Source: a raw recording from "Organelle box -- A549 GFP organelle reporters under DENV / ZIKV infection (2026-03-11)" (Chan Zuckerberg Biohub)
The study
Live A549 human lung adenocarcinoma cells, each well carrying one GFP-tagged organelle marker, were imaged in 3D every 6 h on a spinning-disk confocal, either uninfected (two wells) or infected with Dengue or Zika virus. Filming began a few hours after virus was added to the infected wells; no dose is given.

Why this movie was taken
It is one field of uninfected control well B3, one of 17 control fields with this marker, collected for comparison with 9 Dengue and 9 Zika fields. It was not chosen for what it shows and may be uneventful. Left: GFP-tagged PNPLA2, a marker for lipid droplets, as a maximum projection that may not span the cells' whole depth (gamma 0.7; brightest parts can saturate). Right: label-free phase of the same field, one plane. There are only 4 frames, at 0, 6, 12 and 18 h after the first; cells can move, divide or detach unseen between them. Scale 0.353 µm per pixel. Contrast is fixed across the set; bleaching, drift and focus are not corrected. There is no nuclear or membrane label.

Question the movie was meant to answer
In uninfected cells, what do the PNPLA2 signal and the cells' number, shape and arrangement look like over 18 h, and does anything change, as a baseline for the infected wells?

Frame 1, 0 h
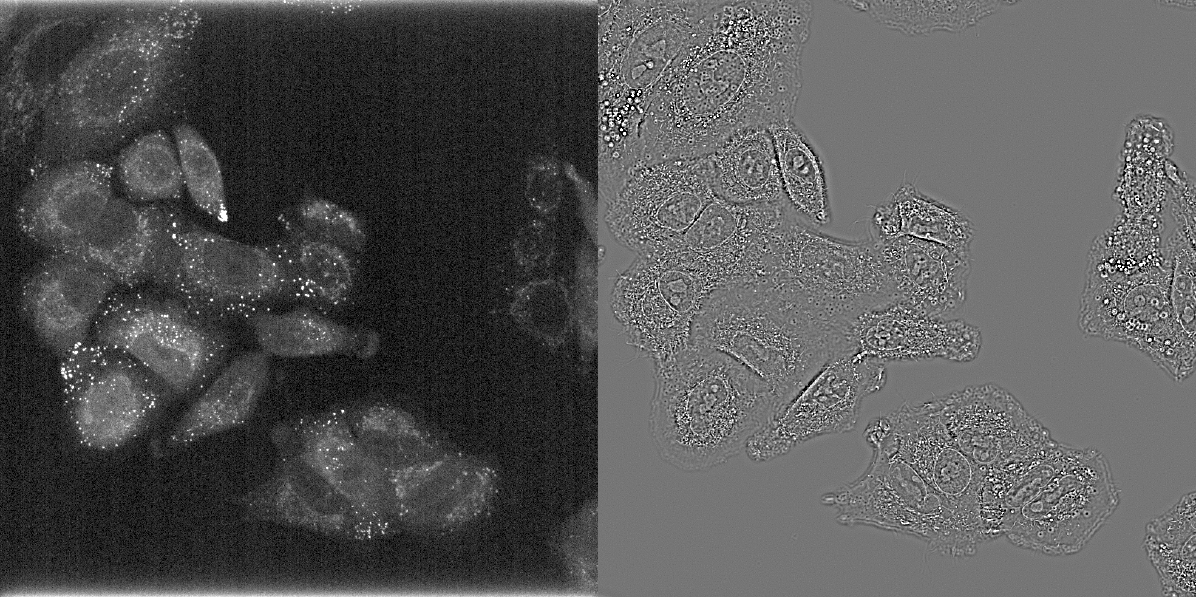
These A549 cells store surplus fatty acids as triglyceride in lipid droplets, fat cores wrapped in a phospholipid monolayer, and PNPLA2 (also called ATGL) is the lipase that starts drawing on that store. Known work places it on the droplet surface, where it clips the first fatty acid from triglyceride; CGI-58 activates it and G0S2 restrains it (PMC3198459). The freed fatty acids can feed mitochondria or membrane synthesis. Dengue and Zika viruses are known to exploit host lipids, so these uninfected cells show how droplets and growth vary without virus.

The cells are now attached and well spread in several islands, about 25 cells in all, covering a little over half of the field, with open substrate left to migrate or divide into. Phase shows intact nuclei with nucleoli, and no cell is clearly rounded for mitosis. PNPLA2 sits in small puncta over a dimmer cytoplasmic and partly reticular pool that may include ER. The puncta tend to coincide with small dense granules in phase, which fits droplets. Neighbours differ widely: some hold dozens of puncta around the nucleus or along one edge, others few, and one spindle-shaped cell packs them into its tip. This probably reflects differences in both reporter level and stored fat. The cells near the right edge, and one at the upper left, hold many large round vesicles in phase that carry no more PNPLA2 than the cytoplasm around them, so those vesicles may be vacuoles or droplets with little reporter.

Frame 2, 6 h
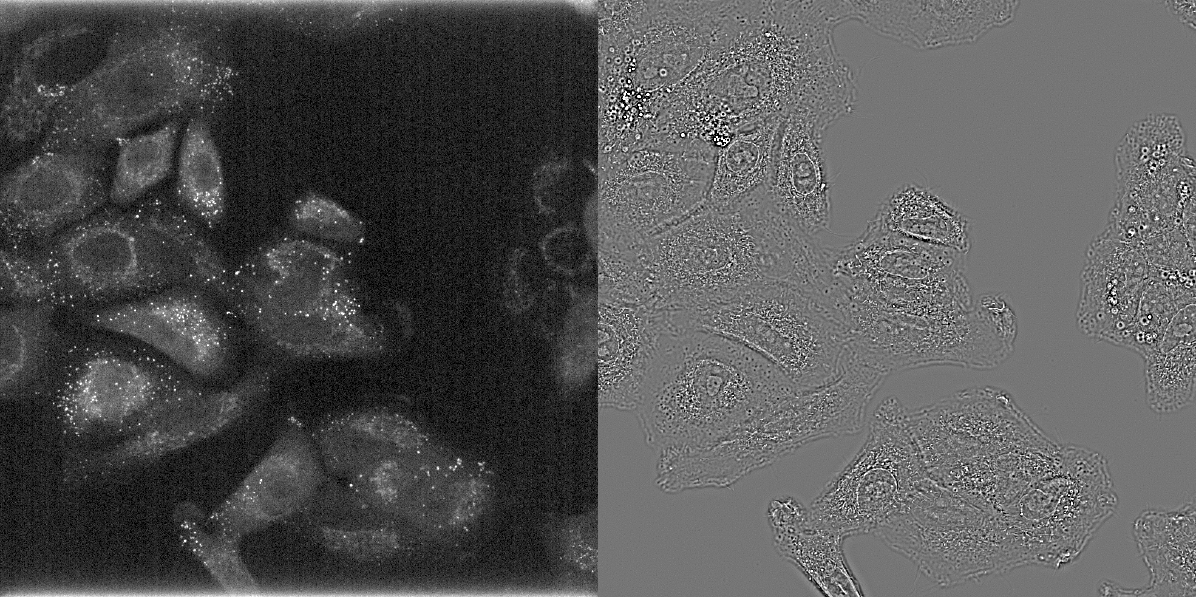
The cells are spreading into free substrate while their droplet pool reorganises, and they now cover about 65% of the field, up from 57%. The main island has flattened and rearranged: its cells look further apart in PNPLA2, but phase shows thin lamellae still joining them. The narrow cell beneath the PNPLA2-bright cell has flattened into a long, thin sheet, and another narrow cell at the island's free edge has opened a broad, ruffled lamella, which probably reflects lamellipodial spreading. An elongated cell now trails past the lower island. No cell is rounded for mitosis, though a division could have finished between frames.

In the spindle-shaped cell, the puncta packed into its tip have spread through its broader lower half. The PNPLA2-bright cell likewise traded coarse clusters at one edge for finer, more scattered puncta beside its nucleus, and the crescent-shaped cell above it lost about a third of its brightest puncta. Droplets are known to move along microtubules (PMC4446796), so dispersal is likely; lipolysis could also contribute, as could a small focus shift.

Across the field the number of puncta held steady, so their density fell by about a sixth as the cells spread. Several main-island cells now show a PNPLA2 rim around the nucleus, as right-edge cells already did, supporting an ER and nuclear-envelope pool. The right-edge cells have also flattened and hold roughly half as many large vesicles, but remain poor in PNPLA2.

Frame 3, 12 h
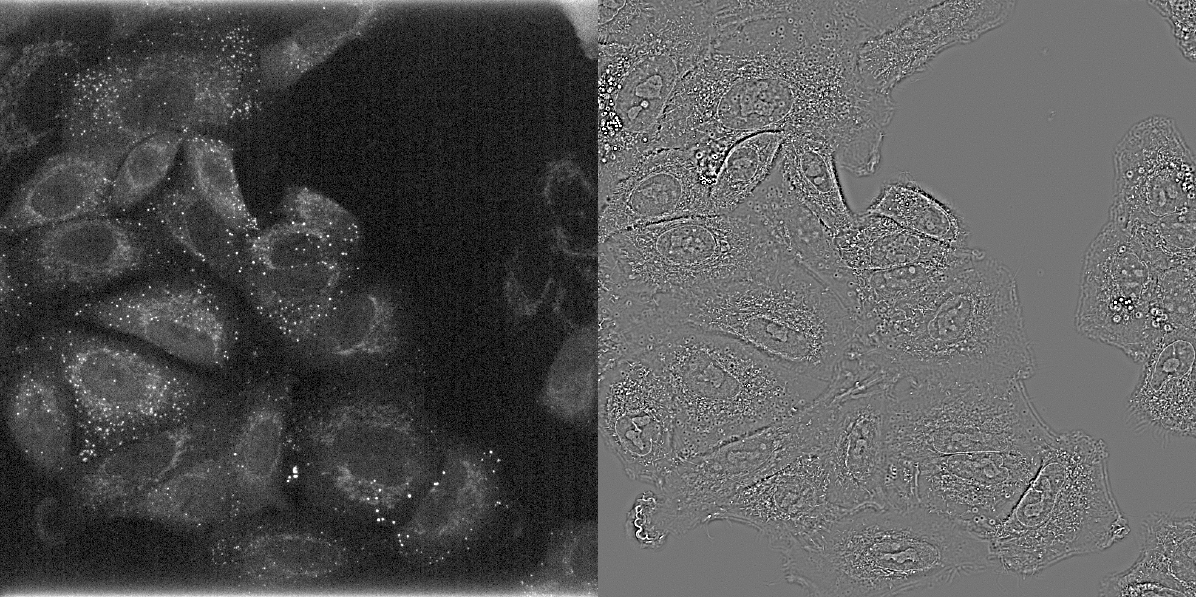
The cells have closed the gap between the two islands by spreading and migrating, making a nearly continuous sheet over about 77% of the field. Where the thin, flattened cell lay at 6 h, two low-PNPLA2 cells now sit side by side, with a third beside them. The simplest reading is that these are the flattened cell plus the two cells that lay at the near end of the lower island at 6 h, though an unseen division is possible; no cell is caught rounded. Above them, the edge cell's lamella now meets the lower island and bridges the former gap.

PNPLA2 was redistributed cell by cell. The bright cell's puncta shifted from one side to surround the nucleus and trail into its lower edge, which suggests continued droplet transport. The crescent-shaped neighbour shows a clearer reticular pool but about as many bright puncta as at 6 h, so there is no sign of further net droplet loss there. Cells of the lower island now carry more very bright spots near their borders, about twenty against about ten before, possibly clustered or enlarged droplets.

The right-edge cells hold about as many large vesicles as at 6 h, gathered in tight clusters in more than one cell, and their PNPLA2 remains low. At the far upper right corner, a strongly and diffusely PNPLA2-bright cell is entering the field.

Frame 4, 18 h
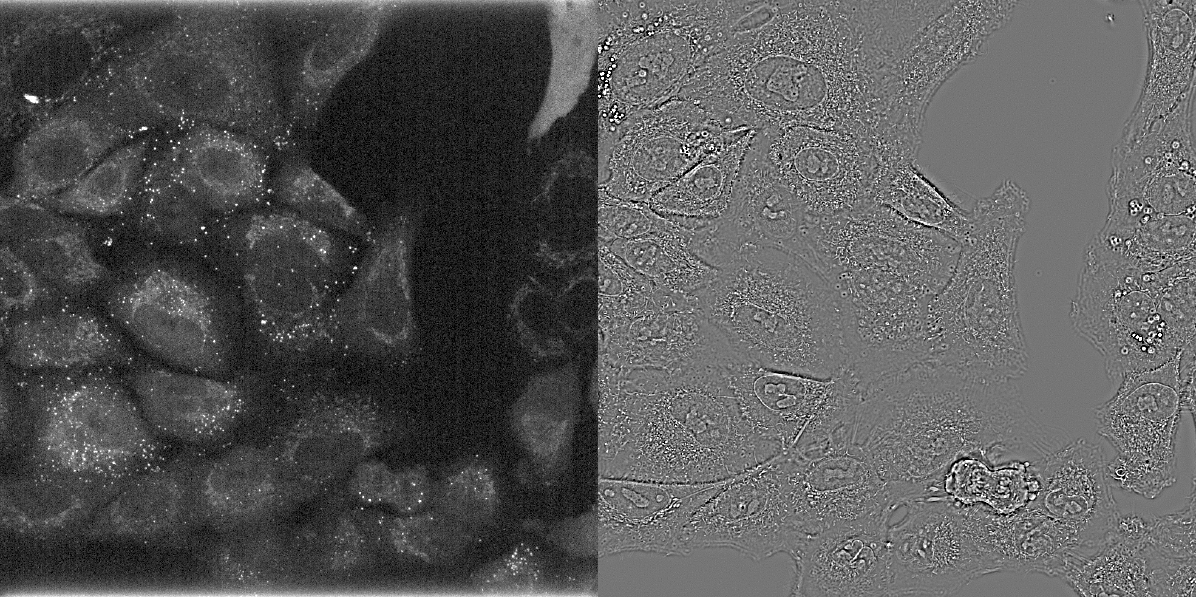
The sheet is still proliferating: in the lower island, one cell appears to be finishing division. Phase shows two small, rounded, thick cells pressed together with thin fibres still holding the substrate, as expected of late cytokinesis. Each carries PNPLA2 puncta, so both daughters probably inherited droplets. The PNPLA2-bright cell now has a puncta-rich neighbour, perhaps a sister from an unseen division, though a migrant is possible. About 35 cells now cover some 85% of the field.

Elsewhere, cells keep spreading and repacking. The spindle-shaped cell has probably broadened, with puncta now around its nucleus, and the neighbouring broad cell has many at its two ends. The crescent-shaped cell keeps fine puncta in its reticular cap but has fewer bright ones than at 12 h, fitting smaller droplets, less reporter on them, bleaching or a focus change. The very bright spots in the lower island have dropped back to about ten, so that accumulation did not last. At the upper right, the cell with strong diffuse PNPLA2 but few resolved droplets, at the field corner 6 h earlier, has extended further in; its brightness probably reflects high expression.

Several right-edge cells still contain large, PNPLA2-poor vesicles, about as many as at 6 and 12 h. Total puncta have risen with the cells, but their density changed little over the last 12 h, so uninfected cells vary more between neighbours than they drift together.

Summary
A549 cells keep surplus fatty acids as triglyceride in lipid droplets. PNPLA2 is known to act at the droplet surface, starting the release that fuels mitochondria and membrane synthesis. At 0 h, well-spread cells formed separate islands, with PNPLA2 in puncta, probably droplets, over a diffuse and partly reticular pool. By 6 h the main island had flattened and spread on thin lamellae, and puncta packed into the spindle-shaped cell's tip had dispersed. That fits droplet transport, although lipolysis, re-formation or focus changes could contribute. By 12 h spreading and migration had joined the main and lower islands, while some lower cells briefly carried more very bright spots near their borders, fewer again by 18 h. At 18 h the sheet was more crowded, and a compact rounded pair was probably finishing division, with puncta in both cells. The strongly diffuse cell at the upper right was already at the field edge at 12 h, so it migrated or extended inward. Differences between cells outweighed a modest shared thinning of puncta.

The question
Partly answered. In all four frames, uninfected cells show PNPLA2 puncta over a diffuse pool, with wide differences in puncta number and position. Detected puncta rose by about a fifth (857 to 1,023), but less than the cells did, so puncta per unit of cell-covered area fell by about a fifth, mostly in the first 6 h. Mean cell PNPLA2 also slipped by roughly a tenth then and stayed level. Two other control fields, one from another well, show a fall in puncta density of about a third at the same detection setting, so a drop of this kind in infected wells would not by itself mean infection. Spreading, bleaching and focus could all produce it. The population grew from about 25 cells to about 35, through immigration and probably division, and cell cover rose from 57% to 85%. There was no widespread rounding or loss. The baseline therefore already includes crowding, droplet relocation and vesicle-filled cells. One field at 6 h intervals cannot give division or death rates or follow droplets.

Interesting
First, the right-edge cells, and one at the upper left, hold large vesicles in phase. At the right edge they carry almost no more PNPLA2 than the cytoplasm around them, although smaller puncta elsewhere do match phase granules. Their number there roughly halved by 6 h, as the cells flattened, and then held. The vesicles could be endolysosomal vacuoles, lamellar-body-like compartments or droplets with little reporter. A549 cells are known to form multilamellar bodies in long culture, where Oil Red O could not tell them from oil droplets (PMC5085087). I am confident of the mismatch, not of their identity. Perilipin-2 would mark droplets; LysoTracker also labels lamellar bodies (PMC3840660), so electron microscopy would be needed to separate those from other acidic vacuoles.

Second, puncta gather at cell tips, edges or around the nucleus, and the spindle-shaped cell changed arrangement by 6 h. Droplet position may follow polarity or local fatty-acid demand. The rearrangement is fairly clear, its mechanism uncertain. Imaging every minute with a lipid dye, with and without nocodazole, would test microtubule transport.

Third, the upper-right cell at 18 h has strong diffuse PNPLA2 but few resolved puncta, and similar cells appear in two other control fields. Overexpressed lipase may have depleted their droplets, or free reporter may hide them. Confidence is low. Oleate loading, a human-selective inhibitor such as NG-497 (atglistatin does not inhibit human PNPLA2, PMC9011347) and a catalytically dead reporter, which still reaches droplets (PMC3138737), each with lipid dye, would distinguish these explanations.

